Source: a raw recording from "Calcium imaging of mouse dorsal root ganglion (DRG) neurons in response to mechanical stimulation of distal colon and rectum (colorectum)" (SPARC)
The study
The authors remove mouse colorectum with spinal nerves and dorsal root ganglia (T12 to S1) still attached, keep them in warm Krebs solution (32–34°C), stimulate the colorectum mechanically and then chemically, and image which sensory neurons respond and where they lie.

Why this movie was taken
It is one of many recordings made to survey colorectal sensory neurons ganglion by ganglion; nobody chose it for what it shows, and it may be uneventful. It is the L5 ganglion of mouse 20200930 (saline group). The stimulus, read from the file name, is graded distension of the colorectum (steps from 15 to 60 mmHg); onset times are not recorded. VGLUT2 sensory neurons express GCaMP6f (brighter when calcium rises); only a small share of a ganglion's neurons serve the colon. Widefield. Left: fluorescence as deposited, reduced in size. Right: same field, aligned, each spot's rise over its baseline relative to its surroundings (black none, white 6%), lightly smoothed in space and time; it hides whole-field changes, and focus shifts, movement or debris can light it up. Rings or crescents there when tissue shifts are probably dust. 175 frames, one kept in 7 of 1225, so brief events can be missed; no time stamps (complete recordings in this series last about 30 to 35 s). Scale not recorded.

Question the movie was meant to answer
Do any neurons in this ganglion change their calcium signal during colorectal distension, and if so which, where and when?

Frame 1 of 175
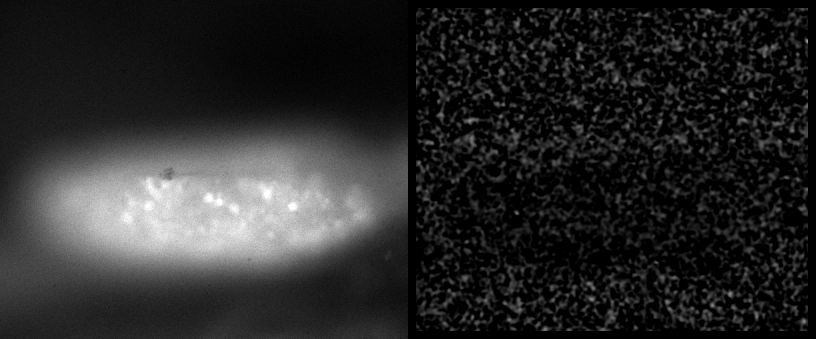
This is an L5 dorsal root ganglion, an elongated swelling packed with sensory neuron cell bodies, its tapered end apparently continuing into nerve or root. Each neuron sends one axon branch to the periphery and another to the spinal cord. In colorectal afferents, stretch of the gut wall opens mechanically gated channels in the endings. The resulting spikes travel up the nerve and can invade the soma, where voltage-gated calcium channels open and GCaMP6f brightens. Graded distension therefore asks which neurons fire and at what load: low-threshold afferents should join at mild pressures, high-threshold ones only near noxious pressures. In mice, colorectal afferents are concentrated in thoracolumbar and lumbosacral ganglia, with L6 and S1 usually richest in the latter group, so L5 may hold few or none.

At present the ganglion gives no sign of evoked activity. A scattered group of somata stands out against haze from deeper, out-of-focus tissue, but their steady brightness probably reflects indicator level, focal depth or resting calcium, and a few may be unhealthy, calcium-loaded cells. The rise map shows no soma-sized increase, only noise, quieter over the ganglion because more light is collected there. Whether distension has begun is unknown.

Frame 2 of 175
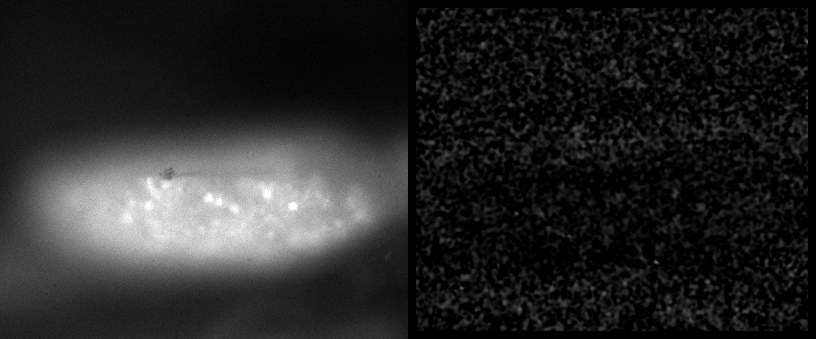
The ganglion's neurons stay quiet over this interval: the same somata stand out at the same brightness, and none shows a soma-sized rise. If this recording has the usual length for the series, only about 0.2 s has passed. GCaMP6f can brighten that quickly during a burst, and somatic calcium usually takes longer than that to clear, so a strong discharge in an in-focus cell would probably show here. One or two spikes could still go undetected: this kind of preparation can resolve single action potentials when filmed at 100 frames per second (PMC6513768), but the frames kept here are far sparser, and haze dilutes the signal of any cell out of focus.

The few pinpoint specks in the rise map are much smaller than a cell body and do not count as responses. The map's overall dimming is reduced noise, not falling calcium. This silence does not yet tell us whether L5 lacks colorectal afferents, because the colon may still be undistended or below their threshold.

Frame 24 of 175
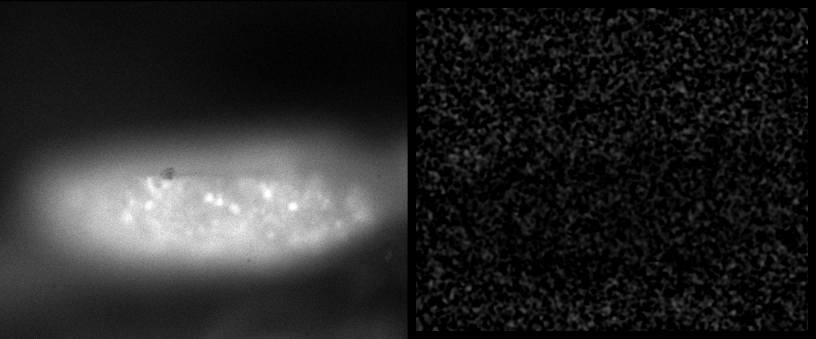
One neuron toward the tapered end of this L5 ganglion probably fires a brief burst early in what is about four seconds. A soma-sized rise appears by frame 6, peaks near 2% at frame 7, has halved by about 10 and is lost by about 15. The same cell brightens by about 3% against its surroundings in the fluorescence while its neighbours stay steady, so noise or a focus change is an unlikely cause. A rise within about half a second, followed by slower loss, suits a few spikes that load the soma before buffers and pumps clear the calcium.

The ganglion then shifts relative to the dust on the optics, by about a tenth of a soma width, from frames 8 to 10, and mostly holds there to 24. A distending gut could pull on the nerve in this way, but a bath or stage disturbance would look the same. The neuron was already brightening before the shift, so that movement did not trigger it, and spontaneous firing is the simpler reading.

No neuron joins while the tissue is displaced. A weak patch in the lower middle of the ganglion at frame 20 barely exceeds the noise and does not last. If the colon is now loaded, no in-focus afferent is firing steadily enough to keep its calcium raised.

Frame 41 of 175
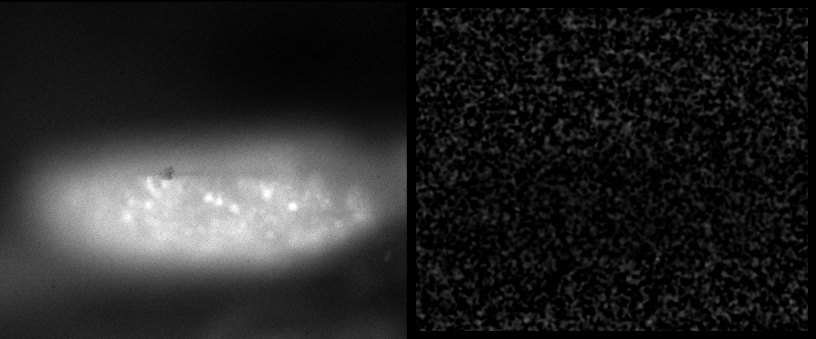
The L5 neurons are quiet for roughly another three seconds, and the neuron that rose near frame 7 gives no further burst. Travel time along the nerve is unlikely to explain such silence: even slow C-fibres, conducting at around half a metre per second, would cover a few centimetres in about a tenth of a second. If the colon has been loaded, its afferents are either not firing enough to raise somatic calcium visibly, or do not have their cell bodies in the focal plane here. Some spikes may also fail where the axon branches, before reaching the soma.

The ganglion returns to its starting position around frames 32 to 40 and begins to shift again at about 41. A diffuse rise along its blurred upper margin covers the same frames and fades as the second shift begins, as expected when a bright edge moves against its own baseline. That match makes a deep neuron an unlikely source. The small, held displacement followed by a return would suit one mild distension step, but the tissue's movement is only indirect evidence of gut pressure.

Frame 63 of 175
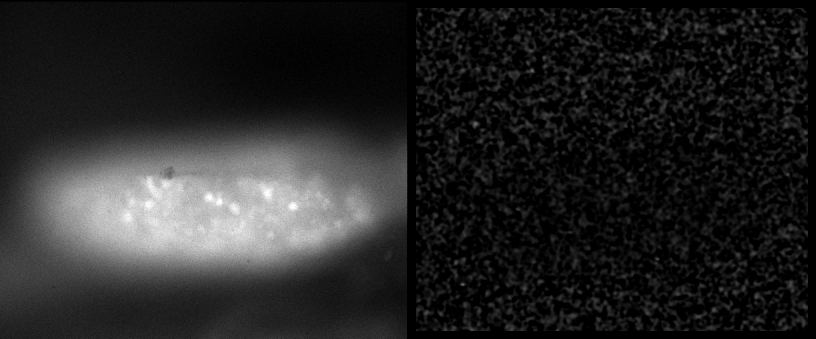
The neuron that rose near frame 7 probably fires again, briefly, during what is roughly another four seconds. Its calcium begins to lift at about 43, peaks at only 1.3% at frame 50, and is gone by about 55. The soma is the same one toward the tapered end, and no neighbour rises with it. A few spikes in a partly defocused cell would produce a signal this small and short.

The ganglion has meanwhile shifted a second time, from about 41, by roughly a sixth of a soma width and further than before, and it holds there through 63. If this is a second, stronger distension step, the neuron fired more than a second after it began and stopped while the load was apparently still held. A steady stretch afferent should have kept firing, so an irregular, spontaneous discharge remains just as likely.

Most mouse L5 sensory neurons normally serve the hindlimb through the sciatic nerve. In this dissected preparation those peripheral axons have probably been cut, so most of the visible cells would have no intact ending for colorectal stretch to excite. Their quiet is therefore expected and says little about colonic afferents.

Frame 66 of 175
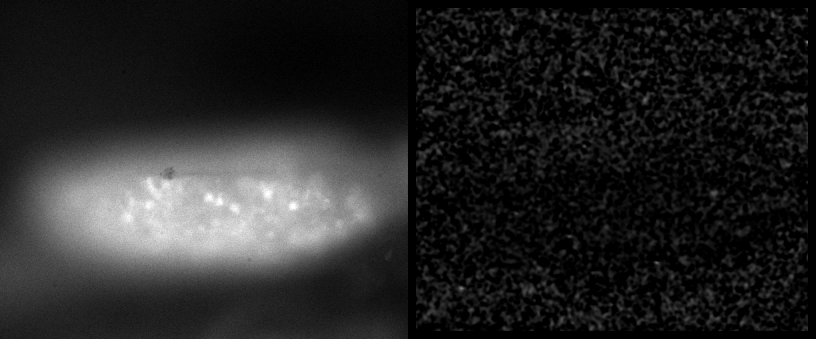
The recurring L5 neuron begins to brighten again over this short interval, probably about half a second. Its calcium is at the noise level at 63, lifts at 65 and reaches about 1% at 66, in the same soma toward the tapered end that rose near frames 7 and 50. Return to one soma-sized place favours a real calcium rise over noise, although smoothing in time links neighbouring frames.

The ganglion returns to its original position at the same moment, between about 64 and 66. If the tissue's displacement marks a pressure step, this neuron starts to fire as the load comes off rather than as it goes on, which is not how a simple stretch afferent should behave. Tissue movement could mimic a rise, but the brighter somata close by stay steady. The pinpoint specks beyond the lower edge of the ganglion are too small and in the wrong place to be sensory somata.

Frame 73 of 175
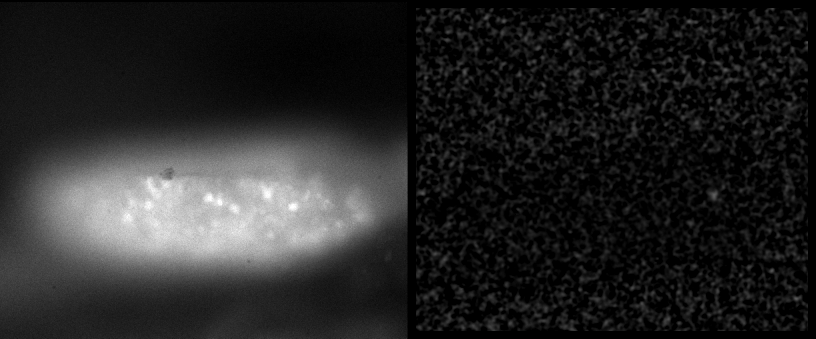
The recurring neuron toward the tapered end of the ganglion is now probably firing in a run of small bursts. Its rise reaches 1.4% at frame 67, falls to about half that at 69, then returns in the same place and holds at about 1.3 to 1.4% from 71 to 73. Recurrence at one soma-sized position, already seen near frames 7 and 50, favours real calcium signals over random noise. A shift in focus should also disturb the brighter somata beside it, and they stay steady.

The rise is too small to pick out by eye in the fluorescence. That would suit a few spikes at low rate, or a cell partly out of focus and diluted by haze. The partial dip within about half a second suggests separate small bursts whose calcium overlaps.

The ganglion sits at its original position through these bursts and starts to shift for a third time only at about 73. If displacement marks distension, the neuron is firing between steps, which points to spontaneous discharge or an after-effect of the last step rather than to stretch held on the gut. The other neurons remain quiet.

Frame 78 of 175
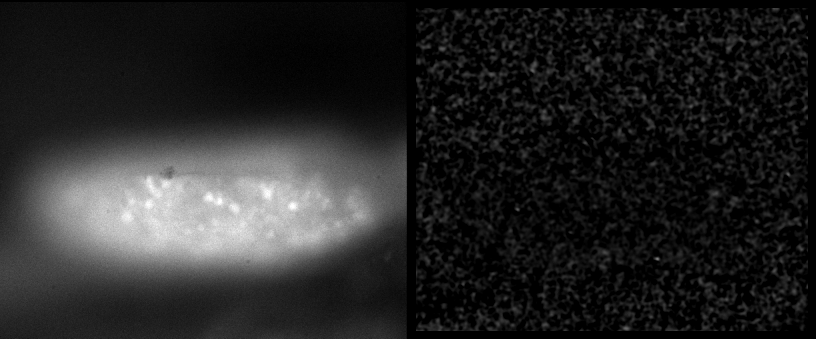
The recurring neuron toward the tapered end nears the end of its run of firing. Its calcium is highest around frame 75, at about 1.5%, and has fallen to about 1% by 78, still above the noise. Decline over roughly half a second suits the end of a group of spikes: buffers and pumps clear the soma while GCaMP6f releases its bound calcium. Smoothing in time stretches the signal somewhat.

A second neuron, two to three soma widths further toward the tapered end, shows a first faint rise at 77 and 78, reaching about 0.9%. Until it recurs or grows it is only a candidate. The other somata stay steady.

The ganglion has shifted for a third time, settling by about 75 at roughly a fifth of a soma width, slightly further than at the second shift. Displacements that repeat and grow suit the graded pressure steps of this experiment pulling on the nerve. The first neuron had been firing since before this shift and fades while it is held, so the apparent load neither started nor sustained its activity.

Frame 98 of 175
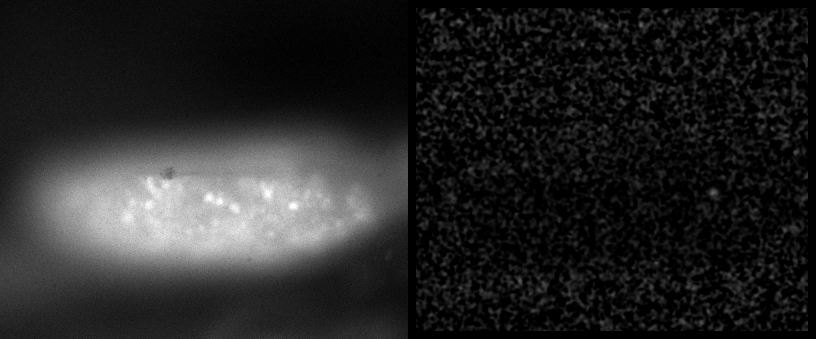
A second L5 neuron near the tapered end fires the strongest burst so far, two to three soma widths from the recurring cell. After the faint rise at 78 its calcium climbs from 81, jumps to a peak of more than 3% at 87, dips at 90, shows a smaller hump at 91 to 92 and is nearly lost by 97. The same soma brightens by about 5% against its surroundings in the fluorescence. Three to four seconds with several humps suits a train of spike groups that load calcium faster than pumps and buffers clear it.

The ganglion stays displaced for the third time from 73 to about 97. The burst starts roughly a second after that shift and ends as the tissue returns, and the cell showed no clear rise during the two smaller shifts. A high-threshold colonic afferent recruited by a stronger step would behave like this, but one burst could also coincide by chance.

The recurring neuron is silent from about 80 to 90, then fires again from 92 or 93 to 98. Both sites are visible at 95, so this is not one soma drifting, and the other resolved somata stay steady. The two cells do not share a common drive here.

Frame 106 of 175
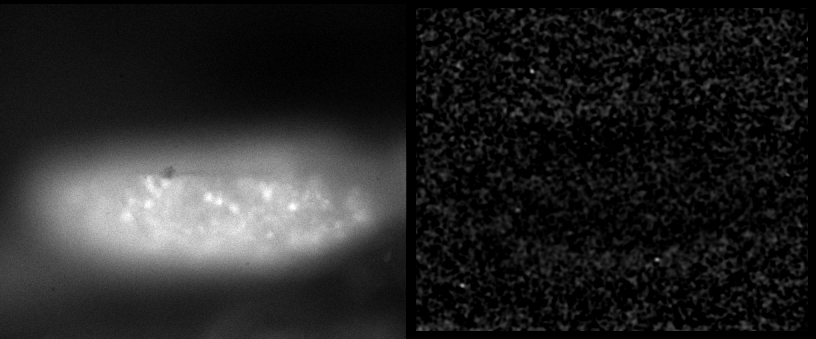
The recurring neuron near the tapered end of L5 keeps firing weakly and intermittently. Its rise falls to about half by 100, returns at 102, peaks at about 1.5% at 103 and weakens again by 105, all at the same soma-sized spot. Two small rises about a second apart suit short groups of spikes, the second arriving before the first has fully cleared, rather than the steady discharge of a slowly adapting stretch afferent. The spike pattern cannot be read from signals this small. The neuron that burst around 87 shows no new rise, so the two cells do not fire together here.

The ganglion lies at its original position from about 98 to 105, so the recurring cell fires while the gut is apparently unloaded. At 106 the ganglion shifts for a fourth time: the sharp specks beyond its lower edge mark places that dust has just left, not active cells. The spot was already fading at 105, so movement is not the main reason for its loss. A further distension step pulling on the attached nerve would explain the shift, but that is an inference from movement; no new neuron responds with it.

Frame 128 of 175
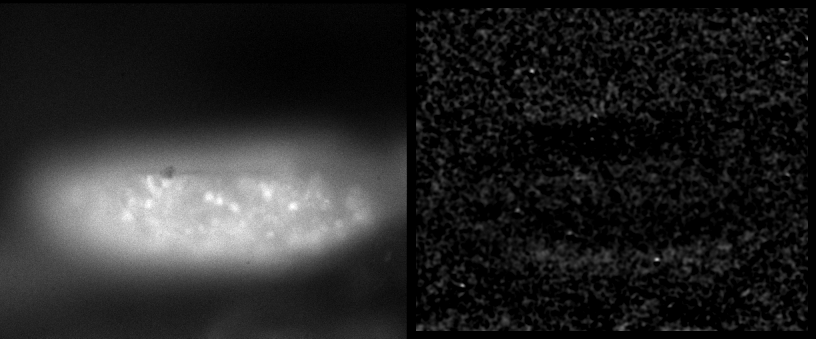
Both active neurons near the tapered end are quiet through the largest displacement of the ganglion, and no other L5 soma joins them over what is probably about four seconds. The neighbouring somata stay nearly as sharp as before, so loss of focus is unlikely to explain this, although single spikes could still be missed.

The ganglion moves by about a third of a soma width at 106 to 107 and holds there through 128, further than at the three earlier shifts. Drift would not step, hold and return like this. The pinpoint specks, the faint rise along the blurred lower margin, the darker band inside the upper margin and the weak patch beside the dark debris all follow the displaced tissue and dust rather than calcium.

If displacement tracks gut pressure, this is the strongest load. A high-threshold stretch afferent should then fire at least as hard as it did at the step before. The neuron that burst around 87 does not, so its earlier burst looks less like graded encoding of pressure and more like a chance burst, or an ending that had adapted or lost sensitivity. The recurring neuron's silence likewise argues against stretch driving it.

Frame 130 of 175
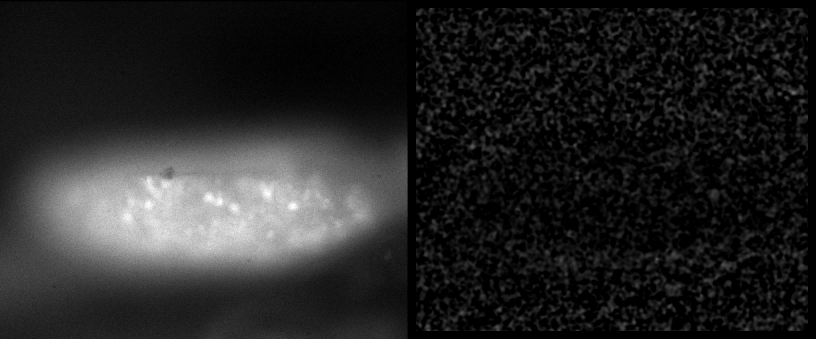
The L5 ganglion moves back to its original position over roughly 0.4 seconds. The dust specks and the bands along both margins weaken together at 129 and have almost gone by 130, as expected if the tissue realigns with its baseline; calcium clearing from separate cells would not follow the ganglion's edges.

This is the fourth displacement of nearly equal length, about 24 frames or 4 to 5 seconds, with pauses of about 8 frames, and on average each moved the tissue further than the last. A published version of this experiment used four pressures of 15, 30, 45 and 60 mmHg, each held for 5 s (PMC6513768). The match suggests that the movements mark the distension steps, with the fourth now released. Colonic contraction is less likely to keep such regular time, and that preparation was bathed in nifedipine, which relaxes gut muscle.

A faint, soma-sized rise appears at 129 to 130 in the recurring neuron near the tapered end. It could be the start of another weak burst, but a comparable patch lies outside the ganglion, and tissue movement coincides with it. Only persistence in the same cell would make it a response. The other neurons remain quiet.

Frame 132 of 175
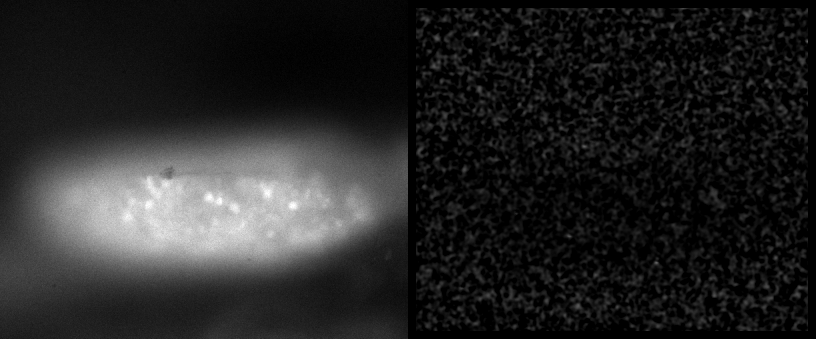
One neuron near the tapered end probably begins another weak calcium rise. The faint, soma-sized spot seen at 130 stays in nearly the same place at 131 and 132, while the comparable patch outside the ganglion is lost and the margin bands left by the tissue shift disappear. That separation makes a movement effect less likely than I suggested at 130, although smoothing in time links neighbouring frames, so roughly 0.4 to 0.6 seconds of persistence is modest evidence.

The spot does not clearly grow, and it is too weak to see in the fluorescence. A few spikes adding calcium about as fast as pumps and buffers remove it would look like this, as would a cell diluted by haze. If the tissue's return marks a pressure change, the firing could be linked to it, but a spontaneous burst would look the same. The other L5 neurons remain quiet, so there is no sign of wider recruitment.

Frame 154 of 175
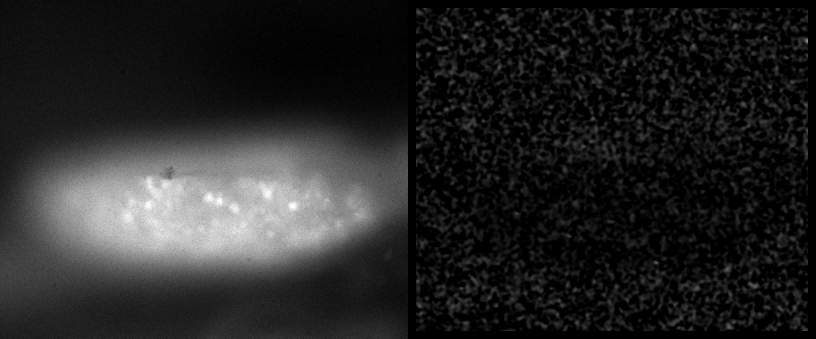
The recurring neuron near the tapered end completes a distinct calcium transient, so the weak onset at 130 to 132 was probably the start of a real burst. The same soma-sized spot reaches about 1.6% at 136, is smaller and dimmer at 139, and is lost in the noise by about 142. It rises for roughly a second and is gone within about another, as expected if a short train of spikes loads the soma and calcium is then cleared. My suggestion at 132 that entry and removal were nearly balanced does not hold, because the signal went on to grow.

The rise is strong after the ganglion had realigned, while the neighbouring somata stay steady, so movement is now an unlikely cause. The soma is in the same place as the one active near frames 7, 50, 67 to 77 and 93 to 105, so one cell probably accounts for all of these. It again starts as a displacement ends, as it did at 65, which could be an after-effect of released stretch; the burst near frame 7, before any displacement, fits spontaneous firing better. From about 143 to 154, probably about two seconds, L5 is quiet, with no wider recruitment.

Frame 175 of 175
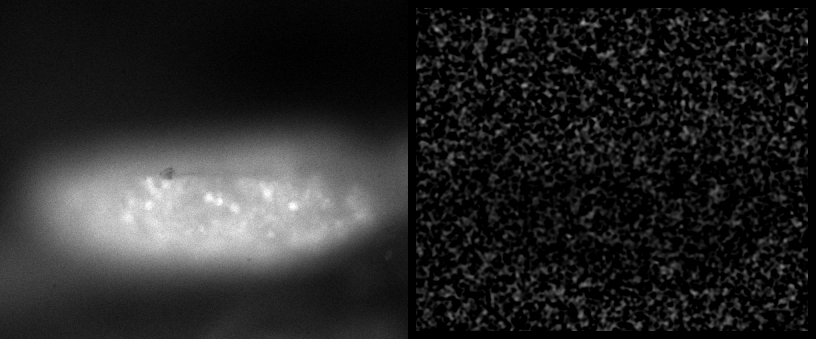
The recurring L5 neuron probably fires weakly once or twice more during what is probably the last four seconds. Its rise builds from about 158 to 1.1% at 162, falls, and returns faintly at 168 and 169; the patch at 175 is doubtful, because noise grows there, probably because smoothing has fewer frames to average. The ganglion does not move during this time, so the cell needs no apparent load on the gut to fire. A diffuse rise below the lower margin grows from about 157, around a dust speck. It is about three times wider than a soma and no tissue shift accompanies it, so drifting debris or something deep and out of focus is likelier than a sensory neuron in view.

Over the whole movie, two neurons near the tapered end probably fired: one repeatedly and weakly from frame 6 onward, the other once, more strongly, peaking near 87. No cell shows sustained discharge, and no growing group joins as the displacements grow, as stepwise recruitment would predict. The recurring cell fits spontaneous firing best. The other fired only during the third of four displacements, so it could be a sparse colonic input, but its silence at the fourth leaves chance as likely.

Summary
In this preparation, colonic stretch should open mechanically gated channels in sensory endings. Spikes would then travel to the L5 ganglion, where calcium entering the soma brightens GCaMP6f. Times below assume a 30 to 35 s recording. Two neurons near the tapered end probably fired. The first, at one fixed site, rose weakly (1 to 2%) and repeatedly: around frames 6 to 9, 49 to 51, 66 to 78, 93 to 105, 129 to 140 and 161 to 164. The second, two to three soma widths away, gave one larger burst at 78 to 96, peaking above 3% at 87 (15 to 17 s). The ganglion itself moved in four held displacements, at about 8 to 31, 41 to 64, 73 to 97 and 106 to 129, growing from about a tenth to a third of a soma width. These probably mark the four distension steps. Both neurons were quiet through most of the largest. Each rise ended within a few seconds, as expected when buffers and pumps clear calcium after short spike trains, and the other resolved somata stayed steady.

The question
The movie answers this partly. Two neurons changed their calcium, but neither followed distension convincingly. No pressure trace exists, yet the tissue's movement offers an indirect one: the same four windows appear in a second recording of this ganglion and in an S1 ganglion from another distension experiment, but not in a recording made during mucosal flow. The S1 recording also contains a cell that rises mainly in the second and fourth windows, so a stepped response can be seen by these means. In L5, the first neuron fired before the first step, in two of the pauses and after the last step, as spontaneous firing would. The second fired only during the third step. In other work all seven L5 colorectal afferents found among 791 were high-threshold, a class answering noxious pressures of 30 mmHg and above (PMC6513768); its silence at the presumed highest pressure does not fit that class well. In the second recording, at another focal layer, a signal at its position came late in the third step and peaked after it. A colonic origin is therefore possible but not shown, and brief or out-of-focus responses may have been missed.

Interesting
1. The first neuron fired in at least six weak episodes, several of them without load on the gut. Spontaneous firing is likeliest; in living mice, reported shares of spontaneously active lumbar sensory neurons range from under 1% to about 10% (PMC11017743). Two bursts began as steps ended, so an after-effect of released stretch is a second possibility. Confidence is high for recurrence and low to moderate for cause. Test: record without distension, then apply local anaesthetic between gut and ganglion.

2. The second neuron fired only during the third step. It could be a high-threshold afferent that then adapted or lost sensitivity, or a chance burst. Confidence is high for the burst and low for the link. Test: repeat the steps in shuffled order, and retrogradely label colonic neurons.

3. The ganglion moved in four growing, evenly timed displacements, matching a published sequence of 15, 30, 45 and 60 mmHg held for 5 s each (PMC6513768). Pressure pulling on the nerve is the likeliest cause; contraction is less likely if the bath held nifedipine, as in that work. Confidence is high for movement and moderate to high for its being a distension clock. Test: film the ganglion with a pressure trace, and tug the nerve gently without distension.

